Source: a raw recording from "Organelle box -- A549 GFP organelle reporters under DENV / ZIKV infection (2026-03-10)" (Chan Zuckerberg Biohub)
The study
Live A549 human lung adenocarcinoma cells, each well carrying one GFP-tagged organelle marker, were imaged in 3D on a spinning-disk confocal in two uninfected wells, one Dengue-infected well and one Zika-infected well. The collection lets organelle markers be compared over time with and without virus.

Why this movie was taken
It is one of 31 uninfected control fields with this marker (wells A4 and B4); this one is from well A4. No virus was added. Left panel: GFP-tagged SLC3A2, a plasma membrane marker, as the archive's maximum projection, which may not span the cells' whole depth; gamma 0.7, fixed contrast, brightest parts can saturate. Right panel: label-free phase of the same field, one plane, reconstructed from brightfield. There is no nuclear or infection marker. Four frames, at 0, 6, 12 and 18 h after the first frame; 0.353 µm per pixel, with fluorescence reduced in size. Cells can move, divide or detach unseen between frames. Bleaching, drift and focus are not corrected. Fields of one well may overlap and are not independent replicates. The field was not chosen for any event.

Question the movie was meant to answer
Without virus, do the SLC3A2-GFP signal and the cells' shape, number and arrangement change over 18 h, and if so how?

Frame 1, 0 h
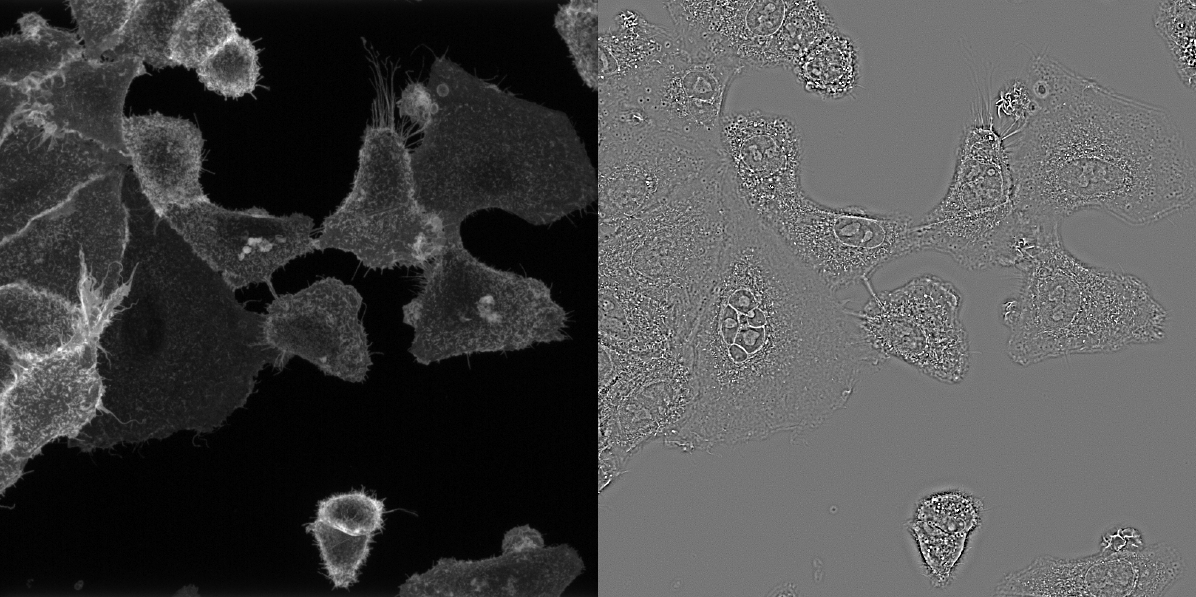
SLC3A2 (CD98hc, or 4F2hc) is a single-pass glycoprotein that escorts amino-acid transporters such as LAT1 to the cell surface and binds β1 integrins, so it links nutrient uptake to adhesion. In A549 cells, an epithelial-like carcinoma line that spreads, crawls and divides, its GFP tag outlines the plasma membrane. This uninfected field asks how much that membrane and the cells' arrangement change over 18 h without virus, the baseline for judging Dengue or Zika effects.

The culture is subconfluent: a cohesive island borders open substrate, with looser cells bridged by thin processes. SLC3A2 sits mainly at the surface, studding it with short microvillus-like projections and strengthening along some cell contacts, where two membranes abut or overlap. Ruffles and long filaments rise from the island, while the fine fibres fanning from one tapered cell are probably retraction fibres left as its edge withdrew. Clustered bright bodies inside two cells may be endosomes or lysosomes holding internalised protein.

Compact cells are bright and broadly spread ones dim, through taller, more folded membrane, different expression, or both. One very large, flat cell has several rounded central compartments in phase, either multiple nuclei or vacuoles. An isolated, bright pair sharing a straight contact could be recent daughters, but no division has been seen.

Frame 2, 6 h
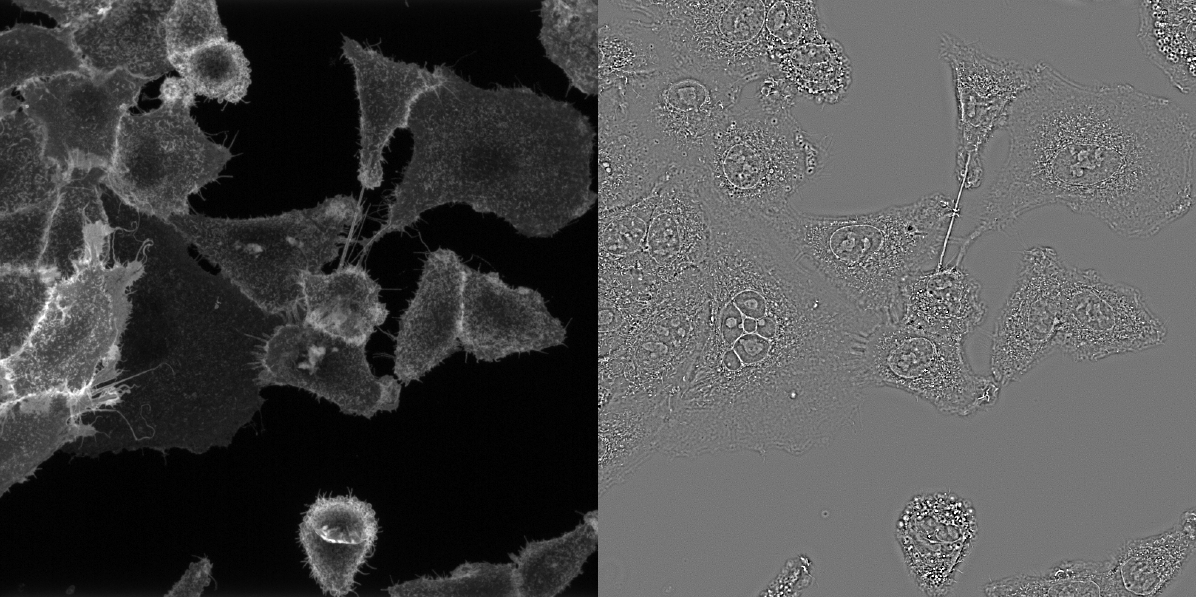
Division and crawling are rearranging the open side of the island, where five cells have become seven while SLC3A2 stays at the surface. The tapered cell has probably divided. A narrow cell now lies where its retraction fibres had pointed, against the large flat neighbour, and a straight bridge about 40 µm long ties it to a compact cell on the other side of the old footprint. In phase the bridge carries a swelling near mid-length, as a midbody would, although a neighbour's edge touches it there. In other epithelial cells, daughters respread along the mother's retraction fibres [PMC7614879]. Two overlapping cells separating is the weaker alternative. Nearby, one cell has been replaced by two sharing a straight, SLC3A2-rich contact, most simply a second division, though a neighbour could have moved in.

A compact cell at the island's margin has spread and dimmed by about 30% without virus, supporting a link between shape and brightness. In the island, a bright cell has pushed a broad sheet over its flat neighbour, whose central compartments persist with nucleolus-like spots, favouring multiple nuclei over vacuoles. Bright bodies have shrunk in one cell, are absent from the new pair and appear in the cell touching the compact daughter. Endosomal traffic could do this, but in projection folded surface membrane could too. The isolated bright pair has not separated and has enlarged slightly.

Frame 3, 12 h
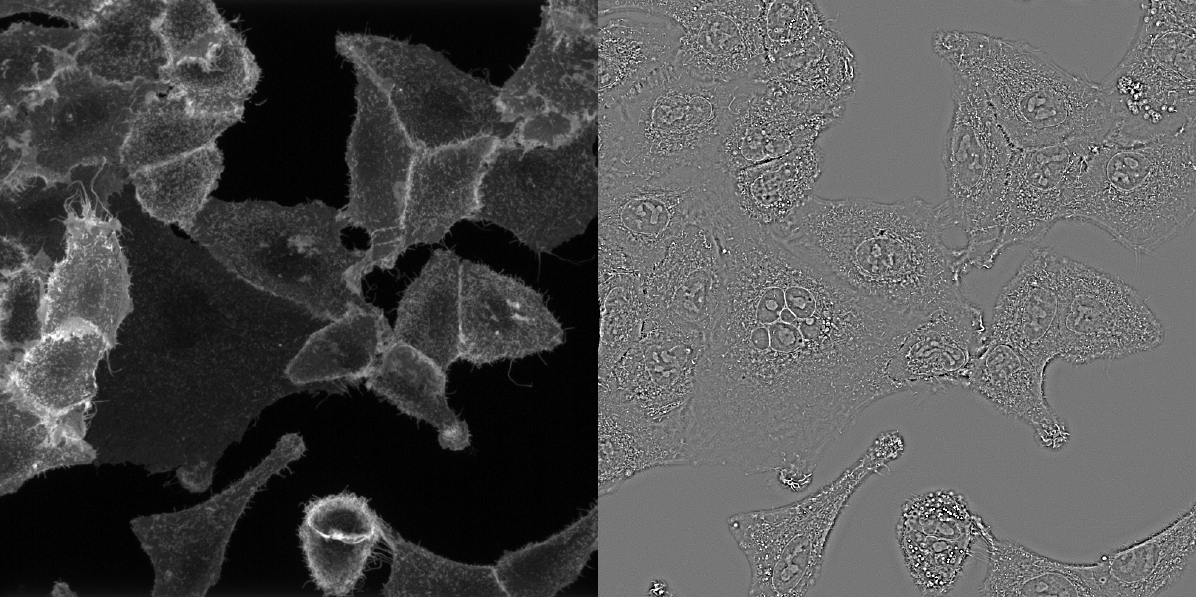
The open-side cells are closing gaps and building a more continuous sheet, with SLC3A2 still at the surface; seven cells have become nine. Where a narrow cell abutted one broad neighbour, four cells now share SLC3A2-rich junctions. The broad cell's nucleus, nearly 30 µm long at 6 h, has gone, and the three cells over its area carry nuclei of about 14 to 17 µm, so it has probably divided. The narrow cell, if newly born, is unlikely to have divided again so soon, so one of the four may be an immigrant. The taut bridge has given way to short membrane sheets reaching the cells beyond. Two cells remain there, one dim and one nearly as bright as the former compact cell, but their identities across the gap are uncertain, so they do not test the link between spreading and dimming.

At the island's margin, two compact cells with a straight contact replace one, probably daughters, and they are brighter than the spread cell before them, which does fit that link. The bright island cell has withdrawn its broad sheet, leaving curled retraction fibres, and a second bright, dome-like cell now overlaps it. The flat cell beneath keeps its clustered compartments. Bright SLC3A2 bodies are prominent again in one cell of the existing pair. The isolated pair is still compact after 12 h, though slowly enlarging and now joined to a neighbour by fibres; this weakens the recent-daughter interpretation, since new daughters usually respread within hours.

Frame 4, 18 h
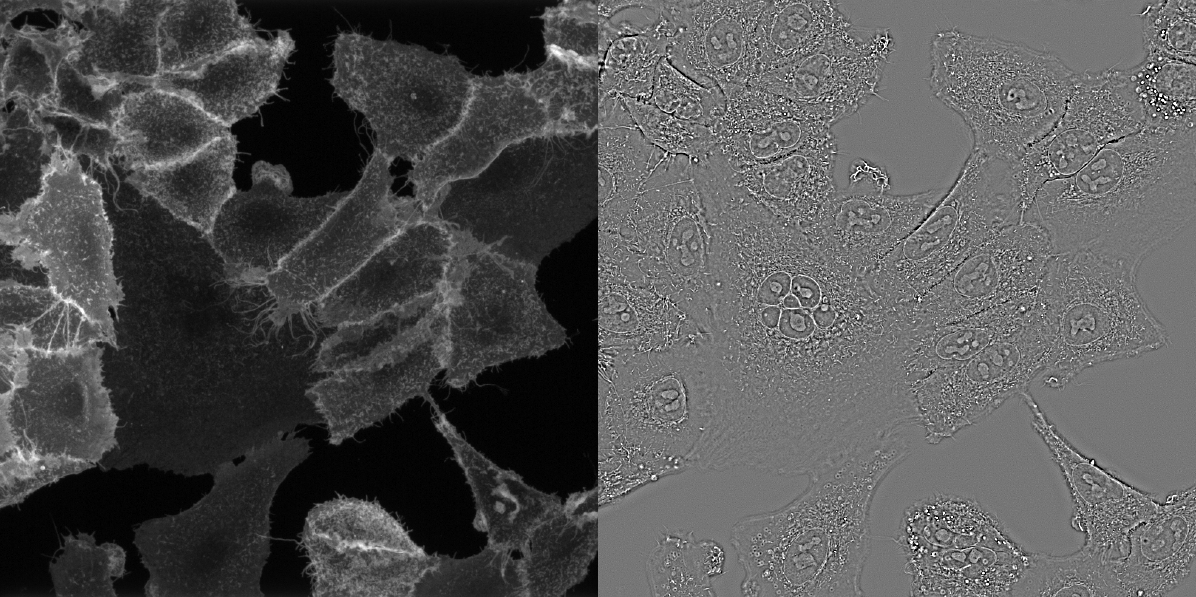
The cells have packed into one connected but still open sheet, covering about 80% of the field against 70% at 12 h, while SLC3A2 stays at the surface. On the open side, the two groups have merged with no clear rise in cell number, so crawling and spreading rather than new cells explain the closure there. Several elongated cells lie side by side along the giant flat cell, with strong signal at their contacts, where membranes abut or overlap. One trails a fringe of curled filaments over the giant, probably retraction fibres from a withdrawing edge.

In the island, two overlapping bright cells have pulled apart, leaving taut membrane fibres; the lower has spread from a compact dome into a flatter sheet about 30% dimmer. The spindle cell near the giant has also spread and now meets its edge. The larger of the giant's clustered compartments show nucleolus-like spots, strengthening the multinucleate reading, although the smallest lack a clear one.

The compact bright pair, still joined, has broadened markedly within the field, its visible area rising by nearly half, and each side of the contact holds a nucleus. A narrow cell with bright internal bodies reaches the merged group by a thin process, though its origin is unclear. Shape and neighbours thus keep changing without virus, while signal per covered area has barely moved since 12 h.

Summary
SLC3A2 escorts amino-acid transporters to the cell surface and associates with β1 integrins there, so its tag reports a membrane that A549 cells reshape as they adhere, crawl, divide and meet neighbours. At 0 h, an island borders open substrate with loosely linked cells. By 6 h, the tapered cell has probably divided, leaving two cells joined by a bridge about 40 µm long with a midbody-like swelling, and another single cell has been replaced by an adjoining two. By 12 h, four cells share SLC3A2-rich contacts on the open side, one broad cell's large nucleus has given way to smaller ones, and cells entering from the field's edge reach the remaining gap. By 18 h, the groups have merged along the giant cell, although about a fifth of the substrate is open. Several compact bright cells flattened and dimmed, while island cells extended and withdrew sheets, leaving fibres. The giant cell kept its clustered compartments, and the isolated bright pair stayed joined throughout.

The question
Largely answered for this field. SLC3A2 remains mainly at the surface in all four frames, and more contacts are outlined as cells meet. Cells cover about 55, 60, 70 and 80% of the field at 0, 6, 12 and 18 h. Total signal, with display gamma reversed, rises by about half in step, while signal per covered area rises only about 6%, all by 12 h; the field gains signal mainly because it gains cell-covered area. Any bleaching is uncorrected but did not produce a net loss. Individual cells do change, dimming by about 30% as they spread (the margin cell, 0 to 6 h; the lower island cell, 12 to 18 h). On the open side, cells number five, seven, nine and nine. Division probably contributed to the early rise, but no mitotic figure was caught and six-hour gaps leave immigration possible. Three other uninfected fields from both wells behave alike: coverage rises 1.4- to 1.7-fold and signal per covered area by 7 to 17%. A few fields from two wells still give only a limited baseline.

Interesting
First, the giant cell's compartments persist for 18 h, shifting from an elongated cluster into a rounder rosette, the larger ones with nucleolus-like spots. They probably represent several nuclei or one fragmented nucleus, from failed cytokinesis, mitotic slippage or fusion; I am fairly confident. Tumour cell lines are known to contain such giant cells [PMC5923373]. DNA and lamin staining would test this, and frequent imaging could reveal the origin. Its surface stays steadily dim, which could mean low SLC3A2 density or merely thin, smooth membrane; surface antibody staining normalised to a membrane dye would distinguish these.

Second, the isolated pair enlarges slowly until 12 h and markedly by 18 h; phase shows nuclei on both sides of the contact by 12 h. Normal adherent fibroblasts complete abscission in two to three hours [PMC5823655], so a pair joined for 18 h is more likely two adherent neighbours than one unfinished division, and another uninfected field holds a similarly persistent pair. Why it spreads slowly is unclear: weak adhesion or stress are guesses. Imaging the midbody, focal adhesions and viability would help.

Third, bright bodies vary between cells and frames, perhaps reflecting bursts of endocytosis or lysosomal storage. Infolded surface membrane is possible in projection. Confidence is low to moderate; z-stacks, Rab5/LAMP1 labelling and surface-antibody uptake would test this.

